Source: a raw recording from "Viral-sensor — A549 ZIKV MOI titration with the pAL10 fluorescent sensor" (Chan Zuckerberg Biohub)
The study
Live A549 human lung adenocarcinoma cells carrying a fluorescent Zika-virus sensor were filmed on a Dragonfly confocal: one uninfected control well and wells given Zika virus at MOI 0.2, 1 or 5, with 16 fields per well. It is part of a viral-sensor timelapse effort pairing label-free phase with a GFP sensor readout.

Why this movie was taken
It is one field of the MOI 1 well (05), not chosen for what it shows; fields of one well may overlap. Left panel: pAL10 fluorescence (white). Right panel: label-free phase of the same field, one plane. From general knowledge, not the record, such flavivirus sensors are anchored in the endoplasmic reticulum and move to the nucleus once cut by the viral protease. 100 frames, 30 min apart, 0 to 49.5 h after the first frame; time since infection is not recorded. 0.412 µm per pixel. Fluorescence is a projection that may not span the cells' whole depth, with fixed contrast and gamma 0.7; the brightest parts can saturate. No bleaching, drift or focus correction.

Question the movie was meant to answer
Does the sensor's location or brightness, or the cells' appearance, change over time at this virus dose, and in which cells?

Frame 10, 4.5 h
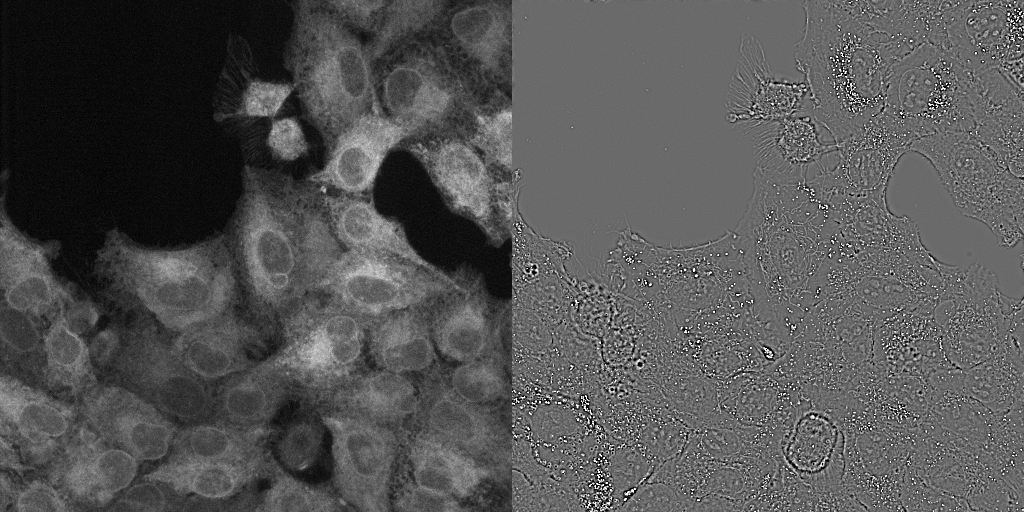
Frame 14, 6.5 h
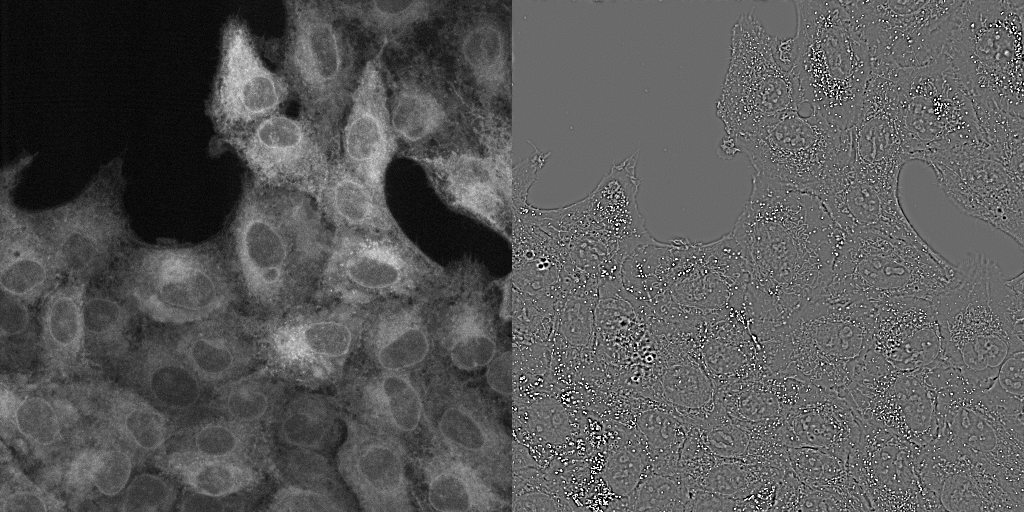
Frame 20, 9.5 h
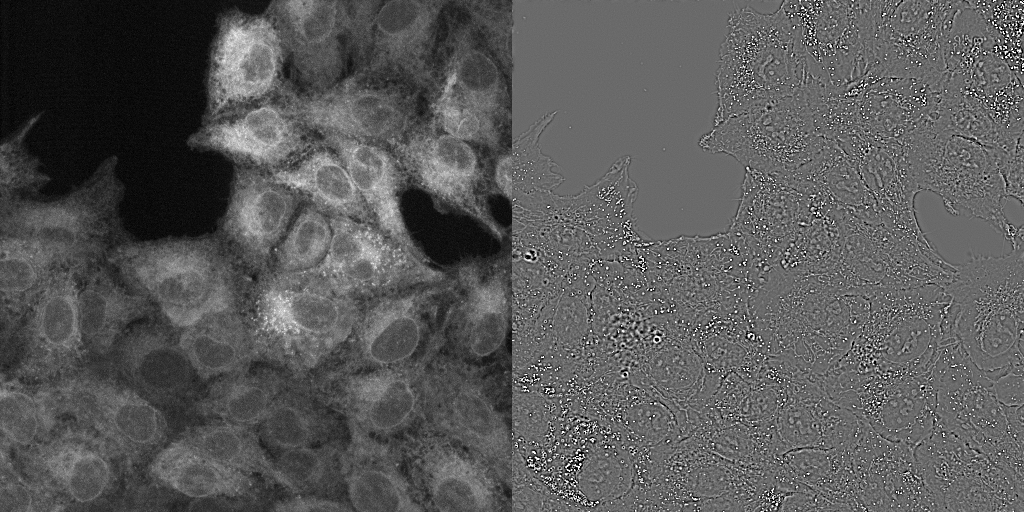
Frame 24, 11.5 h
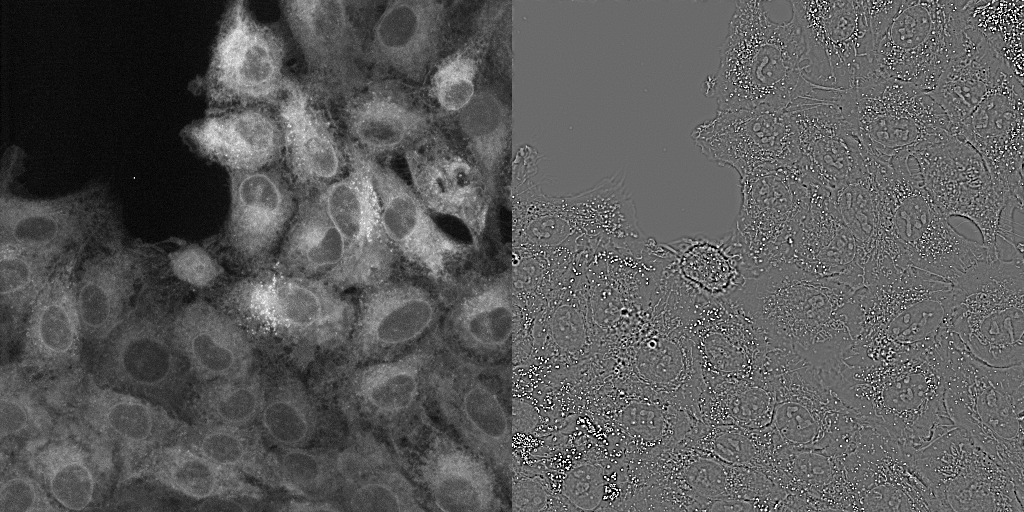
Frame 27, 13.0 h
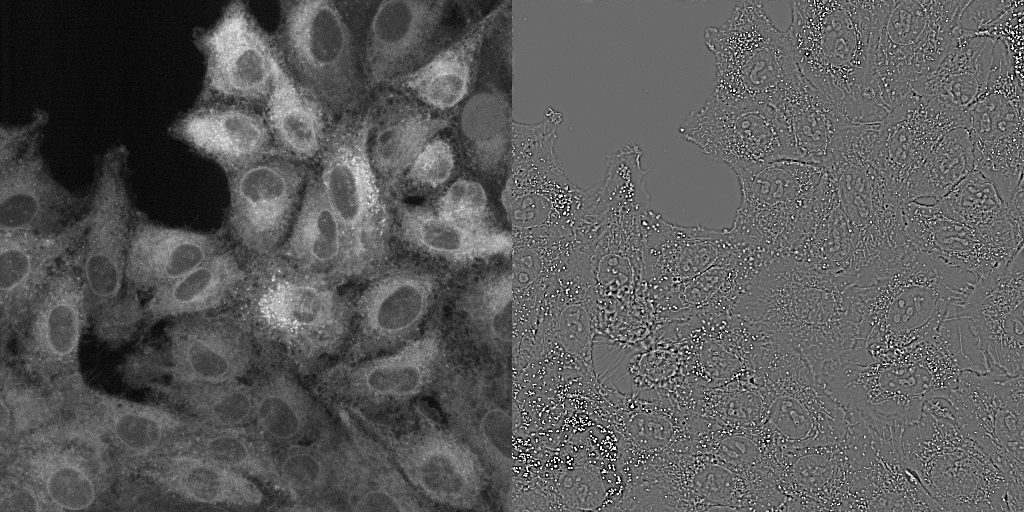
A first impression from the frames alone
The two gap-edge responders appear to be sisters, so three sister pairs show concordant protease readouts. Followed by position, the daughters of the 4.5 h division stay side by side at the gap edge. The lower becomes the gap-edge responder, pale by about 15 h and filled by 16.0 h. The upper becomes the upper-gap-edge responder at about 18.5 h. The notes never link them. With the topmost pair and the probable right-margin pair, all three pairs in which a daughter fills and birth can be assigned are concordant. Onset lag between sisters is near zero for pairs filling within hours of birth, but about 3 h for the pair that fills 10 h or more after birth. This is what inherited intracellular infection followed by independent replication noise would give. Shared exposure at the gap edge, or infection of both daughters after division, is also possible. If inheritance holds, counting responders overestimates independent infections in a dividing culture.

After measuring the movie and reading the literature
Some sister cells report Zika infection together
In six cell divisions at one virus dose, both daughters switched on the Zika sensor, often within two hours of birth, which suggests that infection was already in the mother; the pairs were found by starting from responding cells and no neighbour comparison was made.

The comparison that would decide this, sisters against equally close unrelated cells with every division tracked, was not made. What follows is a set of selected pairs.

The kinship claim holds. The elongated gap-edge cell is in mitosis at frame 9; its daughters lie side by side at frame 10 and can be followed every 30 min. The lower nucleus fills at about 16 h, the upper at 18.5-19.5 h; the lasting rise is 3.5 h apart in a noisy trace. The topmost pair is also secure: mitosis at frame 30, both daughters pale by frames 32-33. The third pair fills in step at frames 70-71, but its birth is lost out of focus, so it is only probable.

Four more pairs turned up in two of three other MOI 1 fields of the same well: one in 002001 and three in 001000. That makes six divisions at MOI 1 with birth seen and both daughters filling. I found no discordant pair, but I searched from responders, and several responders have no assigned sister. Three pairs at MOI 5 also filled, where most cells fill anyway. No filled nuclei were seen in the control frames viewed.

In four of the six, both daughters fill within about two hours of birth. Two new infections could hardly report that fast, so infection of the mother is the best explanation; this is inferred, since no viral protein or genome was imaged. One MOI 5 mother was already filled before dividing. At MOI 1 no mother was measurably filled: the topmost mother was dark, and the 002001 mother's nucleus/ring ratio did not rise. Her puncta are not proof, because puncta-rich cells elsewhere do not fill. The other two pairs, including the gap-edge pair, fill 7-14 h after birth, and for them shared exposure, spread between sisters and shared cell state stay open. Cells beside the gap-edge pair stayed dark to frame 52, yet the adjacent topmost pair filled at the same time as the lower sister, so local clustering is real.

Growth of the sister lag with time since birth is not established: about 0.5-1 h at 7 h and 3 h at 11.5-14 h rest on one pair each, and MOI 5 pairs are mixed.

Projection can hide overlap and blur the first filling by a frame or two, and display saturation limits late brightness; 30-min sampling limits lags below an hour. None can turn an unfilled nucleus into a lasting bright one, but excerpting and selection could inflate agreement. The nearest paper opened uses a similar reporter for dengue without lineage results in the passages read. That infected cells give infected daughters is expected; the modest addition is that some responders here are not independent.

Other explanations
1. Shared exposure, or spread between touching sisters after birth: about 0.35 for the two later pairs, 0.1 for the four early ones. For: the topmost pair and the lower gap-edge cell fill together side by side, and the right-margin pair lies beside a filled nucleus. Against: the elongated cell and the cells just below the gap-edge pair stay unfilled to frame 52. Not tested formally.
2. Shared cell state (sensor level, permissiveness) rather than shared virus: about 0.15, and it may add to inheritance. Not tested.
3. Mitosis itself letting sensor into nuclei: less than 0.05 alone. Against: in the main movie daughters of the 3.0 h division and of the division at frames 24-25 stayed dark in the hours that I could follow. But mitosis could hasten the readout of an infection already there; that is open.
4. Wrong sisters: less than 0.03 for gap-edge and topmost pairs; about 0.25 for the right-margin pair; small but not zero in other fields, viewed every second frame in places.
5. Selection from responders: present, uncorrected, and able to inflate agreement.

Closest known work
PMC9640912 (opened, passages only): ER-anchored, protease-released NLS reporter, live dengue infection in U2OS cells, nuclear signal from about 8 h, none in mock. Same kind of readout; the returned passages contain no lineage or sister analysis. What is left as new is only the sister timing in Zika-infected A549 cells.
PMC6146703 (abstract only): adenovirus genomes tethered to mitotic chromatin go to both daughters. Same idea of sharing at division; different virus and mechanism.
PMC5180086 (abstract only): Zika causes mitotic abnormalities in neural progenitors; no sister timing in the abstract.
PMC6039982 (abstract only): A549 pedigree correlations under a toxin; sisters can be alike without inherited virus.

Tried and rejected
Automatic bright-nucleus detection gave 0-4 hits per control frame, although no filled nucleus is seen by eye in the control sheet, so it was not used for counts. Nucleus/ring ratios at interpolated positions were too noisy for a threshold (unfilled neighbour 0.50-0.99; upper sister reached 1.0 only at frame 41). The rise expected in the 002001 mother's ratio was not found. The lag rule was tried on the added pairs and not established. MOI 5 agreement is not used as evidence of concordance because most cells there fill.

